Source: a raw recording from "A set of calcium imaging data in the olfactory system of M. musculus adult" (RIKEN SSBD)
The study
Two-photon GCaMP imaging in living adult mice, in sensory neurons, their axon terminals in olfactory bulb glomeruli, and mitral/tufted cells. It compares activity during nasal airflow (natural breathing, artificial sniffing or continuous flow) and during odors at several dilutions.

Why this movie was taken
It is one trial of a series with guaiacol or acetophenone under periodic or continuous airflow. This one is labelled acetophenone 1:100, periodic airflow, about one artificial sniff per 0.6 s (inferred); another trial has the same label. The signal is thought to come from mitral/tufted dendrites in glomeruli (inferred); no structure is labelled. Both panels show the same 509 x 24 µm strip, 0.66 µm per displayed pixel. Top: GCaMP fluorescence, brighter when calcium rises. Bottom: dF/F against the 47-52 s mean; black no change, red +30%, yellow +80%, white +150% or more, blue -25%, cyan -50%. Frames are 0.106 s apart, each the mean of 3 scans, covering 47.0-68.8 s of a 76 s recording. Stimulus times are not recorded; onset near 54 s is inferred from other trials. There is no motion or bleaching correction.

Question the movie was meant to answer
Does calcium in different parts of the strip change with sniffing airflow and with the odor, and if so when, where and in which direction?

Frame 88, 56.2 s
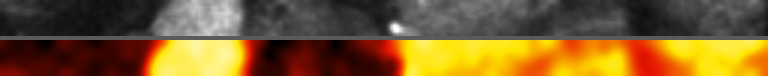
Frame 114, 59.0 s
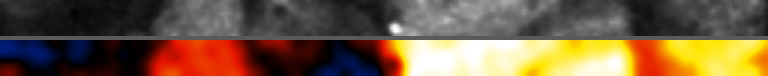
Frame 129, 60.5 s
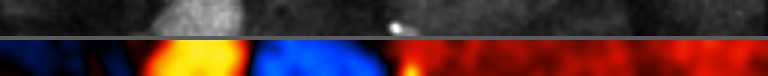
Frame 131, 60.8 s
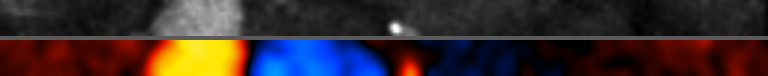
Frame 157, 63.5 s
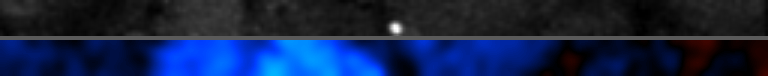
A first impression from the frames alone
When the odor volley goes missing, the first territory skips its usual dip and holds a plateau. Seen: during odor the first territory dips to about +35-50% whenever the territories beyond the bright body peak (for example 59.0 s). When those territories fail to fire at 60.8 s, it does not dip. It stays near +80% at 60.5, 60.7 and 60.8 s, then falls to about +25% by 61.3 s and below its mean by 61.9 s. Inference: odor offset works as a natural omission test. Each odor-laden sniff may cut short the previous burst in this glomerulus through early-phase inhibition recruited by early glomeruli, and the burst runs on when they are silent. This would make the 0.2 s odor lag partly a result of truncation rather than only late afferent arrival. Alternatives are prolonged late input, residual odor or an off-response. The omission occurs once in this trial.

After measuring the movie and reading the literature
A late odor response outlasts the last puff
In one strip of a mouse's smell centre, a late-responding patch dims around the time each new puff of acetophenone arrives, but after the last puff it stays bright a few tenths of a second longer (4 of 4 trials, clearest in 2); why is untested.

The cause cannot be tested here: no single puff is omitted mid-train, nothing is blocked, no axon terminals are imaged in this glomerulus, and valve times are missing. What follows concerns one territory in one field, with one omission per trial.

During acetophenone, the first bright territory is out of step with its neighbours, brightening about 0.2 s after them and dimming as they brighten again. The first reader saw that it fails to dim when they fail to fire at 60.8 s. The pixels confirm this: it holds at +123 to +130% in frames 129-132 while the neighbours return to baseline, then falls. Clipping, motion, frame averaging and color compression do not explain it.

In 4 of 4 acetophenone trials the dip, relative to the preceding peak, is shallowest of eight cycles when the volley is missing. In absolute level this holds in only 2 of 4: the two continuous-airflow trials fall within the range of earlier cycles, though above their downward trend. Both guaiacol trials show the opposite, but there this territory responds in step, so they are a weak control.

If cycles are steady and a volley only adds excitation, removing it could not raise the signal. A net suppressive effect of the next volley on the previous burst is therefore the best reading, about 65% likely. Counting against it: in periodic airflow a clean sniff still arrives. Removing the whole clean-sniff bump leaves the effect in trial 124 (98% against a maximum of 87) but not clearly in 123 (130 against 141). In the continuous trials, estimated activity is near the top of the earlier range, not beyond it at the main decay setting.

The mechanism is open. Early glomeruli suppressing the output cells of later ones for over 180 ms is known (PMC12236928) and fits the timing. Suppression in the sensory neurons would look the same. T3 is probably not the source, since T1 begins falling slightly before it rises. A release at odor end is also possible: another region brightens then in continuous trial 121, and post-odor rebound is known (PMC3578271).

One inference mostly fails. The delay is not chiefly truncation: at the first volley, with no earlier burst to cut, this territory already trails by 0.15-0.16 s in 4 of 4 trials, against averages of about 0.19-0.25 s later.

The likely source paper (Iwata and colleagues, 2017; inferred) could not be opened. What remains as possibly new is the run-on of a late burst in the first odor-free cycle: a modest new case of a known kind.

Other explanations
1. Peripheral suppression: T1's sensory neurons are inhibited or adapted by each fresh pulse, then released. Fits all measurements as well as bulbar inhibition; M/T signals cannot separate them. About 25%.
2. Clean sniff after odor fills the dip. In periodic trials it could supply up to about 25-30 points (126 to 98; 153 to 130) and leaves 123 within its earlier range. Cannot act in continuous trials, where the effect is weaker. Very likely contributes to 123/124; as sole cause of the 4/4 result about 10%.
3. Longer last pulse or residual odor. Last T3 width 0.35 vs 0.31-0.33 s (124), 0.34 vs 0.31-0.34 (123), 0.30 vs 0.24-0.26 (122), 0.32 vs 0.24-0.26 (121), first pulse and transition aside. Could be mere decay without a next rise. T2 and T3 fall promptly. About 10%.
4. Off-response or release from odor-long inhibition. Far-left region rises at the same time: +43% in 121 (baseline SD 7), +16% in 122 (SD 8); in periodic trials its rise cannot be told from clean-sniff drive. About 10%.
5. Train drift with no interaction: T1 simply decays less in the last cycle by chance. Cannot be excluded in the continuous trials alone. About 5%.
6. Artefact: motion, clipping, colour compression, under 3%. Averaging 3 scans to 0.106 s with light smoothing can blur edges and shift timings by under a frame but cannot create a 0.3 s plateau in T1 alone. The excerpt has every frame through offset. Out-of-focus signal from neighbours would make T1 fall with T3, the opposite of what is seen.

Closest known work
NEAREST, PMC12236928 (opened): early glomeruli recruit inhibition that suppresses M/T cells of later glomeruli; excitability lost after about 30 ms for more than 180 ms. Same: early input suppresses a late channel. Left as new: the previous puff's late burst outlasting a missing puff, seen as a natural omission. Differs: that work tests causes with optogenetics within a sniff; here cause is untested.
PMC3578271 (opened): OFF responses (2% of glomerular regions) and post-odor rebound in some inhibited juxtaglomerular cells. Same: release at odor end. Differs: no puff-by-puff shortening of an excitatory burst.
PMC6597857 (opened): artificial inhalation, diverse M/T latencies and durations; phasic suppression rare in GCaMP at 0.25 Hz, more common at 2 Hz in work it cites. Differs: no omitted-pulse analysis in the passages read.
PMC8578712 (opened): glutamate timing onto M/T cells barely changed by GABA-B or glutamate receptor block, favouring peripheral timing; suppressive M/T responses persist under GABA-B block and vanish with glutamate blockers, favouring bulb inhibition.
PMC7335155 (opened): antagonism in odor mixtures at sensory neurons; only general support for the peripheral rival.
PMC7378796 (opened): GCaMP sniff-locking, calcium lag 75-100 ms.
PMC6397952 (abstract only): ON/OFF-like concentration-change cells.
The opened papers were read as passages around search words, not in full. Iwata 2017: not opened.

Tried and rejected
- Absolute level as the measure: separates the missing cycle in 2/4 trials only; continuous trials overlap.
- Clean-sniff subtraction: effect survives in 124, falls within range in 123.
- Window and decay-time choice: ratio robust except 122 at 0.10-0.20 s; activity estimate not separated in the continuous trials at tau 0.25 or 0.4.
- T3 as direct cause: T1 half-fall precedes T3 half-rise in periodic trials.
- First-volley dip as direct evidence of inhibition: none clear.
- Lag as product of truncation: mostly rejected.
- Guaiacol as a strong negative control: rejected. T1 is nearly in step with T3 there (later lag 0.04-0.09 s in 128), so a missing volley lowers it whatever the mechanism.
- Lag script crashed on trial 121; redone in checks.

